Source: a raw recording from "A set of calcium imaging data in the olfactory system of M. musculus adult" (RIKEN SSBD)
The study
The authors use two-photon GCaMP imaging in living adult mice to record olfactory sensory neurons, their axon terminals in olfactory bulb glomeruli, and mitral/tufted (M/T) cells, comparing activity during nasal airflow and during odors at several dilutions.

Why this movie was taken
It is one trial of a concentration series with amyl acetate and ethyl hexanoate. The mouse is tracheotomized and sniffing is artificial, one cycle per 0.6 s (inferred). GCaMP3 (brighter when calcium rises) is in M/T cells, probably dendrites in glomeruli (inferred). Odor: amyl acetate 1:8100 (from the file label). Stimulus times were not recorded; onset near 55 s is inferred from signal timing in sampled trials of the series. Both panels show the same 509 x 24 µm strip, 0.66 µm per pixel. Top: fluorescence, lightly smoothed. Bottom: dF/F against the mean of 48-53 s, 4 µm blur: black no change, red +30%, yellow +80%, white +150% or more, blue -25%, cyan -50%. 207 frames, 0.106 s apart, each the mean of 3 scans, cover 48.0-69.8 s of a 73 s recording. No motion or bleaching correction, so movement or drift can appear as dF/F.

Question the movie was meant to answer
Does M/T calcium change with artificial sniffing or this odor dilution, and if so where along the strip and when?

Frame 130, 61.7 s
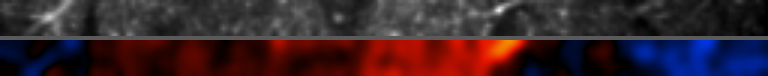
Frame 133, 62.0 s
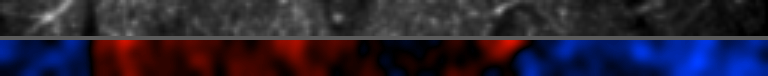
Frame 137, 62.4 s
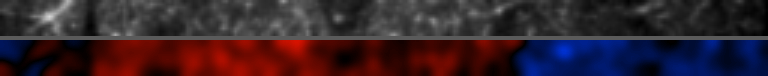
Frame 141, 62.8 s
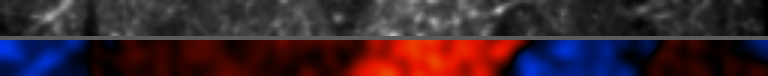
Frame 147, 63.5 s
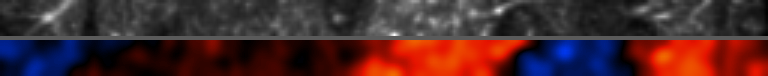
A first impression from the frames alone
Two separated areas restart almost together about 1.7 s after the apparent odor end, skipping the glomerulus between them. Seen: the broad patch climbs from about 10-15% at 62.6 s to 30% at 62.8 s, and the far end jumps to 25-30% at 62.9 s. The area between them, strongly excited during odor, stays about 10% below its mean. Inference: near-simultaneous restart suggests a shared trigger, such as a second weak odor pulse from dead volume, valve switching or desorption, and not two independent rebounds. A weak pulse could miss the middle area if its receptors are less sensitive. That fits its late onset at 55.0-55.1 s and its earlier loss near 61 s. An alternative is a circuit after-response common to two glomeruli.

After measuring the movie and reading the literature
Two odor areas restart, but not always together
After a banana-like odor is switched off, two patches of a mouse's smell centre go quiet and then become active again nearly together in this trial, but in the only other trial with that odor, at a higher dose, they restart 0.7 to 2 s apart, which argues against one shared second whiff without ruling it out.

What cannot be tested comes first: there is no same-dose repeat, odor trace or sensory-terminal recording of these areas. The cause of the restart is therefore untested, and everything below rests on two amyl acetate trials in one mouse.

The event is real. At 1:8100 the broad patch falls from +92% on the last odor sniff to about zero at 62.1 s, then ramps to +30% by 62.8 s. The far end falls to -17%, shows a faint sniff hump at 62.3 s, steps to +22% at 62.9 s and reaches +44% two sniffs later. The area between stays slightly below its baseline. Motion, repeated frames and display do not explain it. Three-scan averaging and the 4 µm blur limit timing to about 0.1 s but could not create the re-rise.

The near-simultaneity is also real in this trial: across 21 settings the two median restart times differ by 0.03-0.40 s. It is not reproduced in the only other amyl acetate movie. At 1:900 the same areas pause and restart, but the far end leads by 0.69-2.00 s in all 21 settings and in every strip pair. My earlier statement that the order reverses does not hold: it depends on threshold. What holds is the widening gap.

Two further observations weaken a shared external trigger. Strips that did not respond to the odor show no extra event around 62.8 s, although two of the three plainly show one near odor end at 61 s. And at 1:900 the middle area stays strongly sniff-locked while the broad patch is almost silent; if it reports lingering odor, the broad patch is not silent for want of odor.

Some results point the other way. The far end's main step peaks on the same sniff, 62.92 s, in both trials, as a timed external event would. An odor-only pulse need not disturb the non-responsive strips. Dose differed between the trials, so one trigger with dose-dependent delays remains possible. A sniff-phase difference between the areas is clear at 1:8100 but small at the 1:900 restart, so I no longer use it.

I favour separate recovery of each area, at about 60%; adapted receptors recovering in a fading odor tail may contribute. Ethyl hexanoate gave an offset burst but no later restart in three of three movies.

Mitral off-responses are known; the nearest paper opened is PMC4219419. The source paper could not be read, only the record. What is left as new is a dose-dependent gap between two areas' restarts: a lead, not a result.

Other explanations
1. Discrete second weak odor pulse reaching both areas: about 12%. For: far-end step on the same sniff (62.92 s peak) in both trials; an odor-only pulse need not disturb airflow strips; the odor lines may differ. Against: the broad patch restarts 0.7-2.0 s after the far end at 1:900; activity builds or persists for seconds; no event in non-responsive strips.

2. Decaying residual odor plus recovery from adaptation: about 40% as a contributor, compatible with the favoured reading. For: the middle lasts to about 66 s at 1:900 but 61.8 s at 1:8100; the far end falls from +139% to near 0 during odor; both areas stay raised for seconds. Against: the far end recovers slightly earlier, not later, at the higher dose; post-odor phase of the broad patch (1:8100) and of the middle (1:900) differs from odor phase.

3. Middle area suppressing the broad patch: about 15% as a component. For: the broad patch rises about as the middle falls in both trials. Against: both are strongly active during odor; at 1:900 the broad patch half-recovers (63.4-64.1 s) well before the middle reaches baseline (66.1 s).

4. One circuit after-response common to both areas: about 15%. For: same two areas in both trials. Against: gap changes from 0.4 s or less to at least 0.7 s.

5. Motion, focus, bleaching, projection or display artefact: under 3%. Against: shift at most 0.5 px, sharp area-specific borders, seen in 2 of 2 amyl acetate movies.

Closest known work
Nearest opened: PMC4219419 (passages). Mitral cells, unlike external tufted cells, occasionally show off-responses, with heterogeneous dynamics. Same: post-odor excitation in mouse M/T cells. Differs: cell bodies; no paired-area restart times found in the passages. Left as new: only the dose-dependent gap between two areas' restarts, n = 2 trials.

PMC3578271 (passages): juxtaglomerular OFF cells respond at isoamyl acetate offset. Differs: cell type; no pause and restart found.

PMC8059884 (passages): glutamate input to M/T cells can return slowly after offset and varies by glomerulus and concentration. Differs: no restart after a silent gap found.

PMC3610170 (passages): apparent offset responses from sniff bursts in awake mice. Differs: sniffing here is artificial and of fixed period.

PMC6397952 (passages): some M/T cells respond to concentration decrements. Differs: spikes, single-sniff scale.

PMC5719977 and PMC11908152 (opened): no matches for offset terms.

PMC4585128: abstract only; habituation reflects reduced peripheral input.

PMC3761593 (odor afterimage): not available. It and Matsumoto 2009 (persistent discharge) were seen only as references; leads, not tests.

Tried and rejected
- Order reversal between doses: claimed first, withdrawn; depends on threshold.
- Half-cycle sniff-phase difference as general: withdrawn; weak at 1:900 restart, drifts at 1:8100.
- Motion: at most 0.5 px, with control (a check failed on a function argument).
- Repeated frames: none.
- Flow or valve event at 62.8 s: not detected in non-responsive strips by a test that detects 61.0 s in edge and L1 but not in L2.
- Sniff pump stop: rejected, rhythm continues in those strips.
- Other odor: largest re-rise after its offset burst 1-7% in broad and far.
- Processing: each frame averages 3 scans (0.106 s), blur is 4 um, and the excerpt ends at 69.8 of 73 s. These limit timing to about 0.1 s and hide the end of the after-activity, but cannot make a 30-46% area-specific re-rise. My 6-frame mean smears by one sniff; the unsmoothed result agrees. Scattered light may mix areas near borders. Detector offset is not subtracted, so percentages are relative; the +150% ceiling is not reached after odor.

